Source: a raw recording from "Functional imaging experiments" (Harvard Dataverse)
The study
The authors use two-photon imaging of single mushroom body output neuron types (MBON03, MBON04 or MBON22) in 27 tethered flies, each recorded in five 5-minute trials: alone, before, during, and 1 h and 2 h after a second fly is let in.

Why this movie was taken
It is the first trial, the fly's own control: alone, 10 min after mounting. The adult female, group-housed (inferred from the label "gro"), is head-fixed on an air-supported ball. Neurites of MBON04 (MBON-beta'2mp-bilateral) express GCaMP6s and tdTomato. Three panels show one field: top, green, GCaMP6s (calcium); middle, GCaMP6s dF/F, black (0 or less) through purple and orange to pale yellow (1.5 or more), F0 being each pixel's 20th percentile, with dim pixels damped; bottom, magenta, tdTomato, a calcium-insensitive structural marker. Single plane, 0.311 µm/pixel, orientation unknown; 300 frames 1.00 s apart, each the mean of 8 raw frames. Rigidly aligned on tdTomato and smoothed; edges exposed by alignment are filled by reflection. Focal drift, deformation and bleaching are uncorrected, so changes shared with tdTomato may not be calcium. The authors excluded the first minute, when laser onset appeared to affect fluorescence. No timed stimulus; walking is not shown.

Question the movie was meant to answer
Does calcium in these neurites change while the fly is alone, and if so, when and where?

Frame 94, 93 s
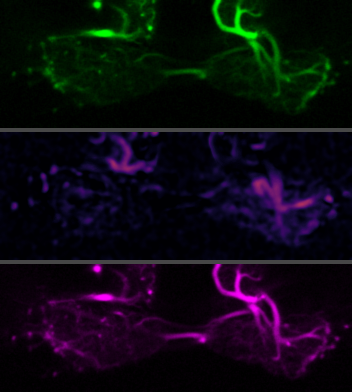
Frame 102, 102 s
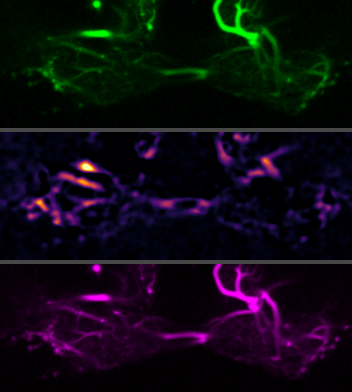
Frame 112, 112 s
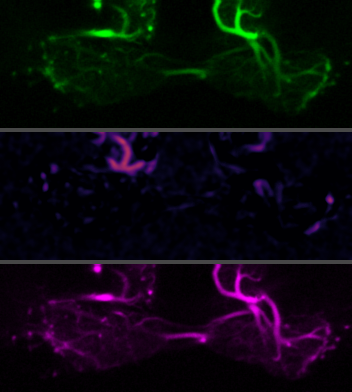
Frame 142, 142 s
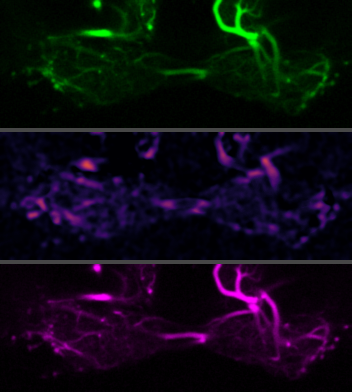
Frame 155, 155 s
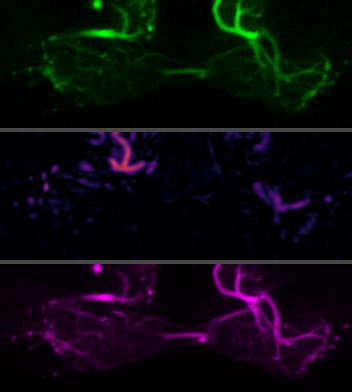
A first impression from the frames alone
Many calcium rises begin just after the brain returns to the curved-branch depth, as if a postural change precedes MBON04 activity. The notes report a zero-lag correlation between depth and calcium, but not an order. Listing the events suggests one: the brain is back at the curved-branch depth by about 90, 112, 155, 190, 214 and 233 s, and shared GCaMP6s rises follow at 90-93, 113-119, 155-160, 191-196, 215 and 233-234 s. In several cases (112, 155, 191, 214 s) the curved branch is already in focus while both meshworks are still dark, and the meshworks fill afterwards at a similar depth, so arrival at that depth does not itself create the haze. Several episodes then fade around a move to the opposite depth (near 99-101, 198-200, 242-244 and 285 s). A movement or posture signal reaching MBON04 could give this order; a common arousal state that moves the body first could too. There are exceptions: the return near 290 s is followed only by a very small rise, the 74 s peak comes before the return, and the 298 s rise begins during a switch near the trunk depth. At 233 s the first step of the rise is mixed with focus.

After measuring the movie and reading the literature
Brain depth and MBON04 calcium shift together
When this fly's brain moves to one of its two usual depths under the microscope, calcium in a memory-centre neuron tends to rise slightly within the same second and shows no consistent further rise afterwards, so there is no good evidence that the movement comes first.

No behaviour trace, second fly or calcium-insensitive green control was available, so the cause of any link between movement and calcium is untested here.

MBON04 is active in a fly that is alone. The GCaMP6s to tdTomato ratio in its fine meshworks rises and falls on both sides together (r = 0.88), while the ratio in the curved branch and spindle-shaped trunk is nearly flat. Most of this variation persists at matched depth, so the large rises are calcium and not focus. The brain also moves between two depths, which tdTomato alone captures.

The reader proposed an order: the brain returns to one depth and calcium follows. For about four of the six named returns this describes the traces fairly. At 190 s calcium climbs three to six seconds later; at 233 s it begins in the same second.

The list is selective. Blind detection finds 15 returns in the main trial after the excluded minute. Calcium steps up in the crossing frame at 13 of them and rises further later at only 9 of 15. Over all five trials the figures are 82 of 114 and 55 of 112, so the later rise is no better than a coin toss. Calcium rises cluster within one second of a return (p = 0.018) but not significantly one to five seconds after it (p = 0.18).

A short lag is expected, because GCaMP6s decays over seconds (established knowledge). With an exponential decay removed, the correlation peaks at zero seconds in five of five trials. A prediction test finds no delayed effect in the main trial, although it detects an injected two-second lag. Against this, the same test is positive in two other trials, one of four onset thresholds favours a delay, and the before trial's average rises two seconds late. A small or occasional delayed component is not excluded, and a sub-second lead cannot be seen in 1-s averages.

What remains is a weak same-second coupling in one fly. In four of five trials it survives in pixels whose tdTomato does not change with depth. In the 1 h trial it largely disappears there in two of three regions, and around returns the before-to-after change is not significant in three of the five trials. The curved and spindle ratios also track depth in some trials, in the opposite direction at 1 h and 2 h. Focus therefore remains a serious alternative, and a shared behavioural state is inference.

Movement-linked activity across the fly brain, mostly starting at or after walk onset, is reported in PMC10168698; axial movement is a known confound (PMC7318612). The source paper was not found. Raw 8-Hz data with the treadmill trace would settle the order.

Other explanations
1. Movement or posture signal reaching MBON04 seconds later. For: 4 of 6 named events; past-depth term significant in 2 of 5 trials; 1 of 4 onset thresholds. Against: later rise at only 55 of 112 returns, decay-removed lag 0 s in 5 of 5. A sub-second lead cannot be tested here. About 12%. 

2. Residual focus effect in the ratio. For: same-frame step; main-trial coupling of changes stronger in pixels whose tdTomato falls (0.36) than in those where it rises (0.14); the supposedly calcium-quiet ratios also track depth once the decay is removed (spindle 0.23 alone and 0.25 before; curved -0.49 and -0.53 and spindle -0.53 and -0.51 at 1 h and 2 h), and the 1 h coupling largely vanishes in depth-flat pixels of two regions. Against: depth-flat pixels keep the coupling in the other four trials (r 0.24-0.41 with fixed background), green alone in those pixels shows it too (0.20-0.47), per-frame background makes little difference, and at 1 h and 2 h the curved and spindle ratios go in the opposite direction. About 40% as main source of the zero-lag coupling; it is not the source of the large rises, which persist at matched depth. 

3. Calcium precedes movement. Past calcium improves prediction of depth in 5 of 5 trials (p up to 0.010), but with present calcium included this is what undoing the indicator filter gives. About 5%. 

4. Selection: six events chosen from 15 returns. Supported for the apparent order; does not explain the zero-lag coupling.

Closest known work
Nearest: PMC10168698 (opened, passages read). Spontaneous walking comes with near-global activity change in the fly brain; most regions start at or after walk onset, and some mushroom body compartments had trials rising before it. It cites mushroom body dopamine neurons correlated with walking. Same: movement-linked activity, including mushroom body compartments. Differs: behaviour measured directly, faster imaging, no MBON04, no brain-depth index. 

PMC7318612 (opened, passages read): in mice, axial shifts during locomotion contaminate calcium signals, and correcting them changes the activity-running correlation. Same: the optical confound. Differs: mouse cortex. 

PMC4416108 (opened, keyword passages only): odour tuning and memory roles of M4/6 MBONs including beta'2mp; the passages read say nothing on movement. 

Left as new: only a weak same-second depth-calcium coupling in MBON04 of one fly, cause untested.

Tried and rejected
Movement size rather than direction (|depth change|): no family-wise significant peak in alone, before or during (p at least 0.076); correlations with calcium change at -1 to +2 s no larger than 0.23 in any trial. Settled-only returns (depth high for 4 s): 3 in the main trial, calcium change from +1 to +4 s 0.046, -0.034 and 0.063, too few to conclude; in the before trial five averaged 0.073, driven by three; in the during trial two gave 0.231 and -0.053. Background choice (fixed or per frame) made little difference. Saturation and repeated frames excluded. High-pass window did not move the lag.

Could processing produce it? Each frame averages 1 s, which hides sub-second order and can make a quick sequence look simultaneous; combined with indicator decay it can make simultaneous changes look like a lag. Rigid alignment leaves depth and deformation uncorrected. Per-pixel dF/F makes the focus switch look like activity in the curved branch; the ratio was used instead. A single plane cannot separate depth from calcium fully. Gamma was inverted before measuring; smoothing remains.

